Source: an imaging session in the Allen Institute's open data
# The last millimetre and the long drink: superficial motor cortex while one neuron fetches water

One neuron near the surface of this mouse's motor cortex was given control of a water spout. Each time it brightened, the spout stepped toward the mouth. The neuron showed little sign of learning its job. It fired about twelve bursts a minute, early or late in a trial, and earned water on about a third of trials.

Its neighbours followed the spout and the drink. One barely responded to the first seven steps, even when the tongue was already touching the spout, and for most of the session came on strongly at the eighth. A sequence of activity then ran through the population until the spout left, ending in cells that became active only late in the drink. Two other cells were almost silent for the first minutes of the task, switched on within half a minute of each other, and stayed on.

## The circuit and the task

Layer 2/3 of motor cortex receives input from sensory cortex and thalamus and feeds the deeper neurons that project to the brainstem and spinal cord. It is therefore a place where sensation, movement and outcome can meet. Single motor cortex neurons can be trained to fire more when their firing is rewarded, as Fetz showed in monkeys (1969, Science). A brain-computer interface of this kind is useful because the experimenter knows exactly which cell causes the reward.

The mouse was a five-month-old female carrying the red calcium indicator jRGECO1a under the Thy1 promoter, which labels cortical pyramidal neurons (Dana and colleagues, 2018, PLoS One). The imaging plane lay 125 µm deep in primary motor cortex, near the top of layer 2/3. The animal had also been prepared for work on the noradrenergic locus coeruleus, and the colour of these signals is not documented. Most came from patches the size of a cell body, so I treat them as local neurons rather than noradrenergic axons. The experimenter chose 19 patches. Two overlapped, which leaves 18 cells.

Each trial began with the spout withdrawing, followed 0.18 s later by a sound cue. Whenever the fluorescence of the chosen cell, the conditioned neuron, passed a threshold, the spout advanced in steps of 0.68 mm. Nine steps within ten seconds brought it to the goal, where a lick released water. The spout withdrew four seconds later, or stayed longer if the conditioned neuron was active. The session held 27 minutes of imaging in four blocks with different thresholds, and 51 of 138 completed trials were rewarded. How much training came before this day is not known.

Below, "waiting" means the time between the cue and the goal or the time limit. Response sizes are percentages of a cell's resting fluorescence, measured from its average during waiting unless stated otherwise. A "burst" is a clear calcium transient; spikes were not recorded. Shading and error bars in the figures are standard errors.

## A sequence runs from the spout's arrival to its departure

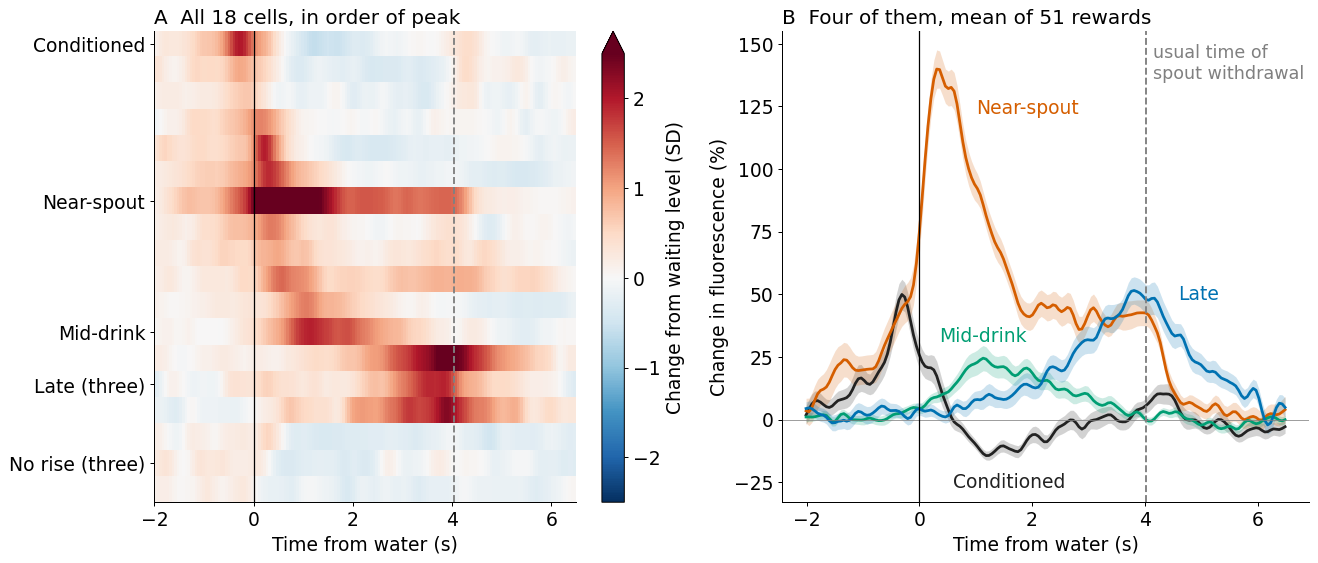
Seventeen of the 18 cells changed their activity around reward by more than they did at randomly shifted times. Fifteen rose, and their peaks fell into four groups. Three, including the conditioned neuron, peaked 0.15 to 0.3 s before the water. Seven peaked 0.1 to 0.5 s after it. Two peaked at about 1.1 s, and three did not peak until 3.8 to 3.9 s. The conditioned neuron's leading place is built into the task, since its activity causes the reward.

Water did not start the sequence. All seven cells of the second group were already rising before the drop, and five of them also rose when the spout stalled, dry, one step short of the goal.

The order in the first 25 rewards predicted the order in the last 26, with a rank correlation of 0.90. Odd and even rewards agreed less well, at 0.60, so the broad groups deserve more trust than the exact ranks. The sequence is also an average: 12 of its 15 members rose clearly above their waiting range on fewer than half of the rewards.

The cells did not simply brighten together, as they would under a glow from the surrounding tissue. The median correlation between two cells was only 0.10, and some dimmed while others peaked. The brain, tracked about once a second, shifted by less than a micrometre on average after water. Allowing for that movement reduced the main early, middle and late responses by about a tenth at most.

The sequence probably reflects the stages of taking a drink: meeting the spout, lapping quickly, then slowing. Motor cortex is known to carry licking signals (Mayrhofer and colleagues, 2019, Neuron), and in rat frontal cortex much apparent reward activity is tied to consumption (Horst and Laubach, 2013, Frontiers in Neuroscience). Nothing here shows that one group of cells excites the next. Each could be driven separately by what the mouth and body are doing.

## One cell marks the spout's last millimetre

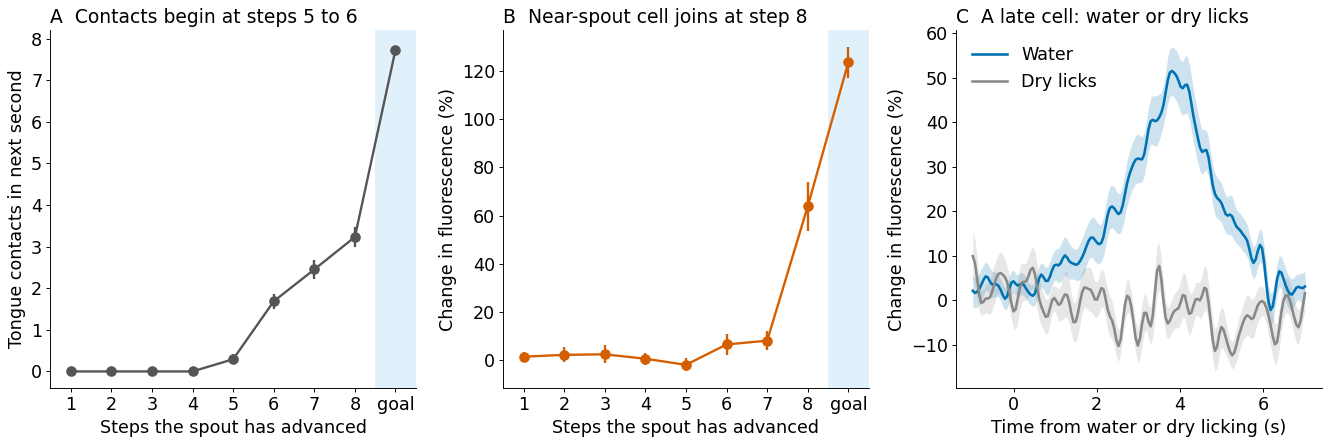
The strongest responder rose by about 120% in the first 0.8 s after water. On 47 of 51 rewards it exceeded a level that it reached only 5% of the time during waiting. From that alone it would be called a reward cell. But the spout often stalled on its way in, and those pauses separate position and licking from water.

The tongue first reached the spout at the fifth or sixth step. In pauses at the seventh step the mouse made 2.5 contacts a second, yet the cell rose by only 8% (31 pauses). One step closer, still with no water, the mouse made 3.2 contacts a second and the cell rose by 64% (26 pauses). An advance of 0.68 mm thus produced about half of the full reward response. I call this the near-spout cell.

The number of licks does not explain the jump. Among pauses with two to four contacts, the cell rose by 12% at steps six and seven and by 56% at step eight (p = 0.0002). Licking still mattered: at step eight, pauses with more contacts had larger responses (rank correlation 0.56). During drinking the cell settled to a plateau near 40%, then fell back within about half a second of the spout's usual withdrawal.

This boundary was not fixed. In six pauses at step eight during the first minutes of the task the cell rose by only 14%, against about 85% in later ones (p = 0.002), although it responded at the goal throughout.

The simplest guess is touch. At the eighth step the spout may begin to meet the lips or facial hairs, or the tongue may strike it differently, and somatosensory input could carry that to motor cortex. A small change of posture would move such a boundary. The cell also responded briefly when the spout withdrew after a failed trial, even from beyond the tongue's reach (24% above the preceding half second, 33 trials), and six other cells rose at these restarts. The response began as the spout moved, just before the cue. The spout could have brushed the whiskers, or its noise could have provoked a facial movement. Expectation of water is another possibility, because closeness and expectation grow together in this task.

The cell's reward response grew from about 100% in the first three blocks to about 145% in the last. It was also larger after long gaps between rewards, which might suggest surprise. That link was no longer reliable once time in the session was allowed for (correlation 0.21, p = 0.16), so the session does not establish a prediction error.

## Three cells come on late in the drink

Licking was fastest just after the water, at 8.0 licks a second, and slowed to 5.9 by about three seconds. The late cells did little during the fast licking and climbed as it slowed, although from drink to drink their responses were only weakly tied to lick rate (correlations of −0.2 to −0.3). The clearest one, shown in panel C above, reached half of its peak at 2.7 s and its peak at 3.8 s. It rose above its usual waiting range on 33 of 51 rewards.

Between three and four seconds after water, the three late cells stood 42%, 64% and 21% above their waiting levels. At the same delay after 20 bouts of dry licking they stood at −3%, −2% and 0%. One of the three signals came from a very small patch and correlated with another (0.37), so it could be a dendrite of the same neuron.

The spout's departure does not trigger these cells, because they began to climb more than a second before its earliest withdrawal. It does seem to cut them short. On 11 rewards when the spout stayed longer, they were together about twice as active five to six seconds after water (p = 0.01). The sequence's four-second length is therefore probably set by the apparatus.

These cells could signal that the drop is running out, accompany swallowing, or anticipate the withdrawal. In the cerebellum, Purkinje cells ramp up before a mouse stops licking (Gaffield, Sauerbrei and Christie, 2022, eLife), but this mouse was still licking in the last second before the spout left on 50 of 51 rewards. The dry bouts do not separate water from prolonged licking, because they held only about 7 contacts in three seconds against 21 during drinking. What the session shows is that the late cells follow a sustained drink, and that a few licks are not enough to recruit them.

## The conditioned neuron drives the spout without clearly learning to

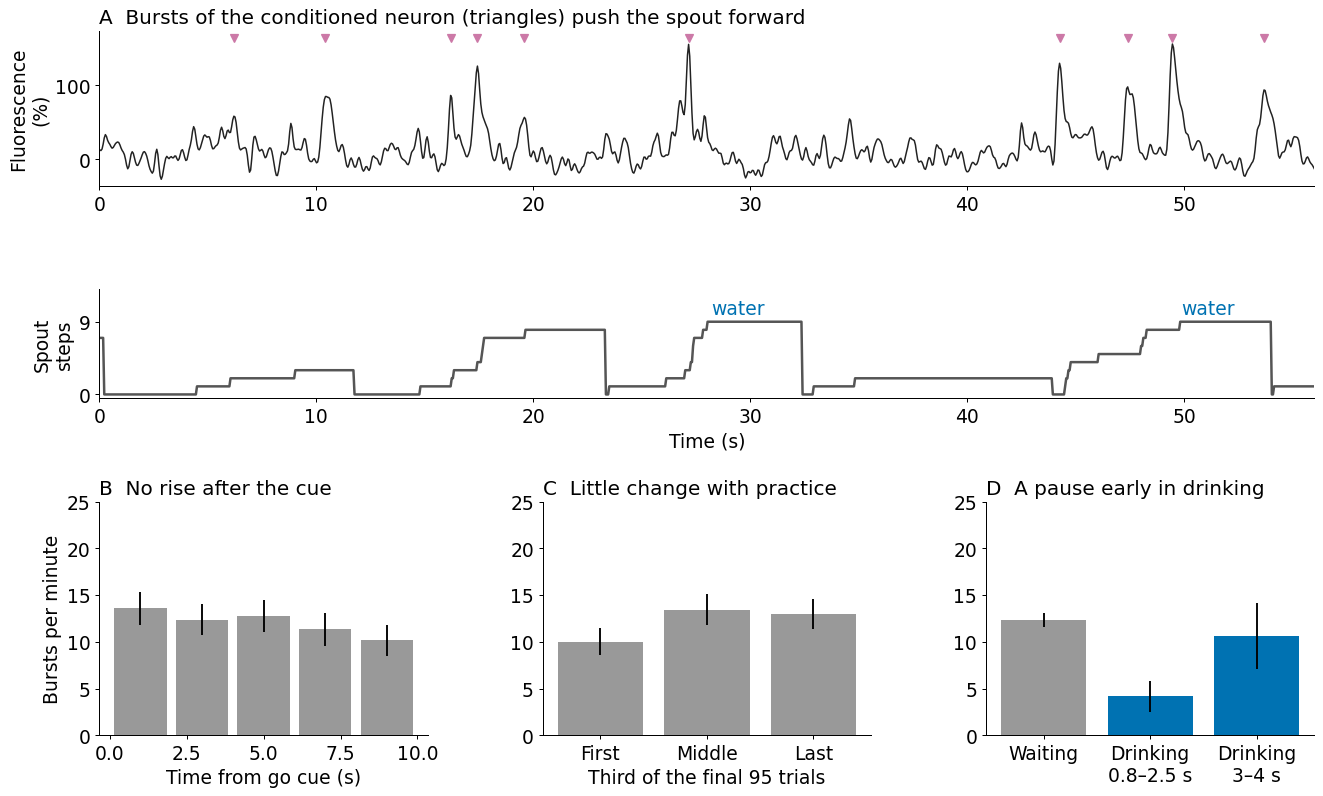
The conditioned neuron produced 312 bursts. A typical one lifted its fluorescence about 80% above rest and lasted 0.2 to 0.3 s at half height. The spout followed roughly 0.2 s later and moved about two steps per burst. Small flickers that just crossed the threshold, hard to tell from imaging noise, accounted for 46% of all steps. Flickers alone were not enough: in a simulated replay of the last block with the bursts removed, no trial reached the goal.

A neuron under deliberate control might be expected to fire after the cue, or to fire more as the goal came near. This one did neither clearly. It gave 13.6 bursts a minute in the first two seconds of a trial and 10.2 in the last two. It gave 12.3 a minute with the spout far away and 10.5 with the spout within the tongue's reach. Between trials the rate was 9.0, only modestly below the waiting average of 12.3. Replaying its real activity through an approximation of the spout's rule gave 33 successes in the final 95 trials, close to the actual 31. Randomly chosen stretches of its activity outside drinking gave 29, with a chance range of 20 to 38. With drinking included they gave 27, so a small benefit of timing remains possible.

Practice brought no more water. Across thirds of that final block, with the threshold fixed and the cell's resting brightness fading by 4%, the mouse won 12 of 32, 11 of 32 and 8 of 31 trials. The burst rate went from 10.0 to 13.4 to 13.0 a minute. That rise is borderline (p = 0.03 to 0.16, depending on what counts as a burst), and the neuron had already given 12 a minute in the second block. Success depended heavily on the threshold. Both short blocks, which had lower thresholds and a somewhat brighter cell, were won on every completed trial. Under the easiest of those settings the final block's activity would have won all 95.

The neuron was only weakly coupled to its neighbours. Its correlation with any other cell was at most 0.19. When it burst with the spout still far away, seven to nine of the other 17 cells rose with it, but only by about 3 to 10%.

The mouse was nonetheless engaged. It was already licking in the second before the spout arrived on 50 of 51 successes, and collected the water a median of 0.10 s after arrival. One possible reason for the weak learning is that the rewards carried poor information. Progress accumulated over about seven seconds, and only 55% of arrivals had a clear burst in the preceding second. A plasticity rule that strengthens recently active synapses would often have had nothing to credit. That is a guess, and these 18 minutes at a fixed threshold say nothing about learning across days.

## The neuron that earned the drink quiets during it

From 0.8 to 2.5 s after water the conditioned neuron's burst rate fell from 12.3 to 4.2 a minute. It gave 6 bursts where 18 were expected (p = 0.001), and its mean fluorescence dropped by 9%. By three to four seconds the rate had recovered to 10.6, although the mouse was generally still drinking.

This was not just fatigue after firing. At a matching delay after 192 unrewarded bursts, the neuron gave 10.1 bursts a minute. Four other cells dimmed in the same early part of the drink, by 3 to 4%. Dips that small could come from the surrounding tissue or from movement, and allowing for movement shrank the conditioned neuron's own dip to 6%. A shared dimming would also hide small bursts. Allowing for it leaves 10 bursts against 17 expected (p = 0.05), so the true fall may be nearer 40% than two-thirds.

The lull coincides with the peak of the mid-drink cells. One explanation is that the neurons active in drinking recruit local inhibition, which quiets their neighbours. Another is that the conditioned neuron normally accompanies some small movement that the mouse stops making while it drinks.

## Two silent cells switch on and stay on

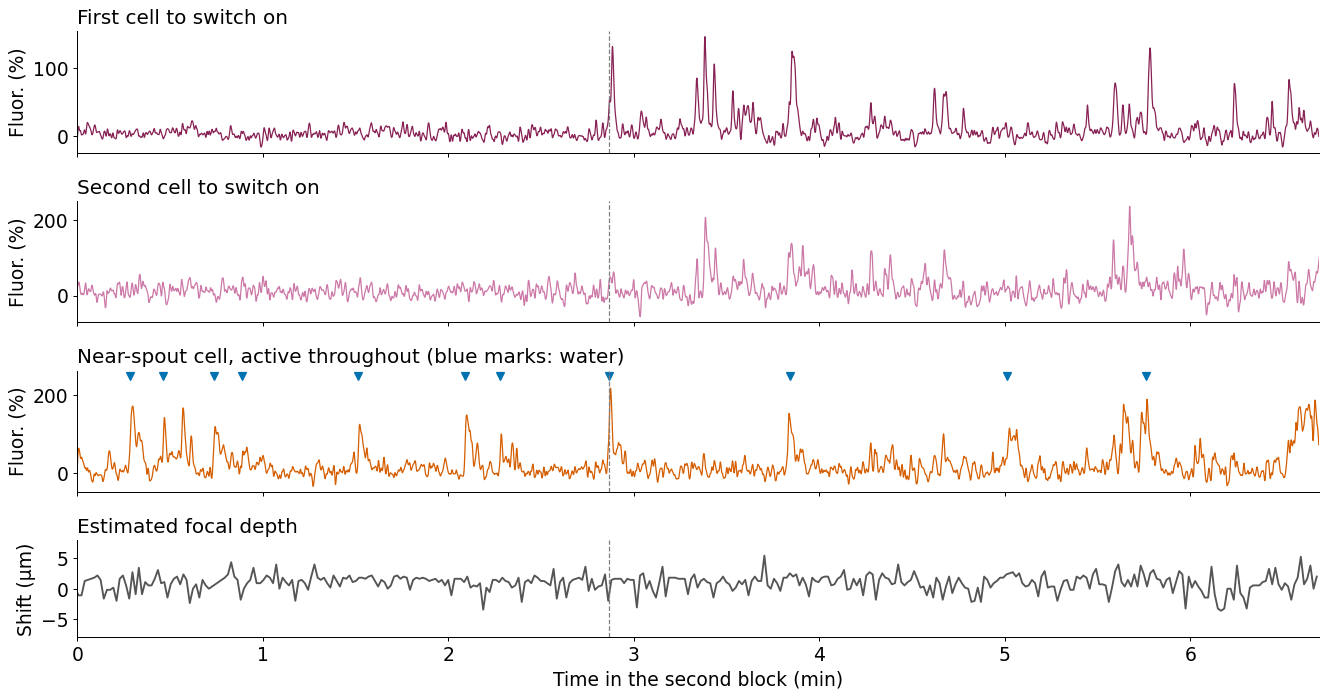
The least expected change involved two cells that had no control over the spout. In the first 3.7 minutes of task imaging, which included twelve rewards, each produced a single detectable transient. About a second after the thirteenth reward, marked by the dashed line, one of them gave a large transient. The other began 27 s later. For the remaining 23 minutes of imaging they produced 7.3 and 4.9 transients a minute, up from 0.3. Most other cells' rates changed less than twofold.

Both then took part in the reward sequence, one just after the water and one in mid-drink, and both responded when a new trial began after a failure. Their reward responses varied together from trial to trial (rank correlation 0.54). They were not one patch counted twice, since their noise was unrelated, though the second was small enough to be a dendrite.

A change of focus is an unlikely cause. The switch came in the middle of an unbroken recording, the estimated depth moved by no more than about 0.2 µm, and each cell's resting brightness changed by less than 4%.

Other things changed at about this time. Rewards grew scarce: at an unchanged threshold, the mouse had won 7 of 14 trials and won 4 of the next 20. The brain's sideways jitter rose from about 0.5 to 0.75 µm, as it might in a more restless animal. The near-spout cell's strong responses at step eight all came afterwards. My guess is that the mouse adopted a new posture or movement, and that these two cells belong to it. Rapid synaptic plasticity is also conceivable, but a shared change of input more easily explains why two cells started so close together. I noticed the switch after the fact and it happened once, so it is an observation to look for in other sessions.

## What this session adds

In this small sample from one mouse, superficial motor cortex came to distinguish a spout that was almost at the mouth from one 0.68 mm farther away, and it distinguished the start of a drink from its later seconds. Nearly silent cells could join in within half a minute. All of this went on while the one cell that controlled reward changed little.

The cells were hand-picked, so the fractions do not describe layer 2/3 as a whole. No pupil, face or limb measurements were available, which leaves touch, movement, arousal and expectation entangled. The most informative next tests would be to withhold water at the goal and to vary the size of the drop. The first would show whether the near-spout cell needs water for its full response. The second would show whether the late cells follow the clock or the end of the drink.

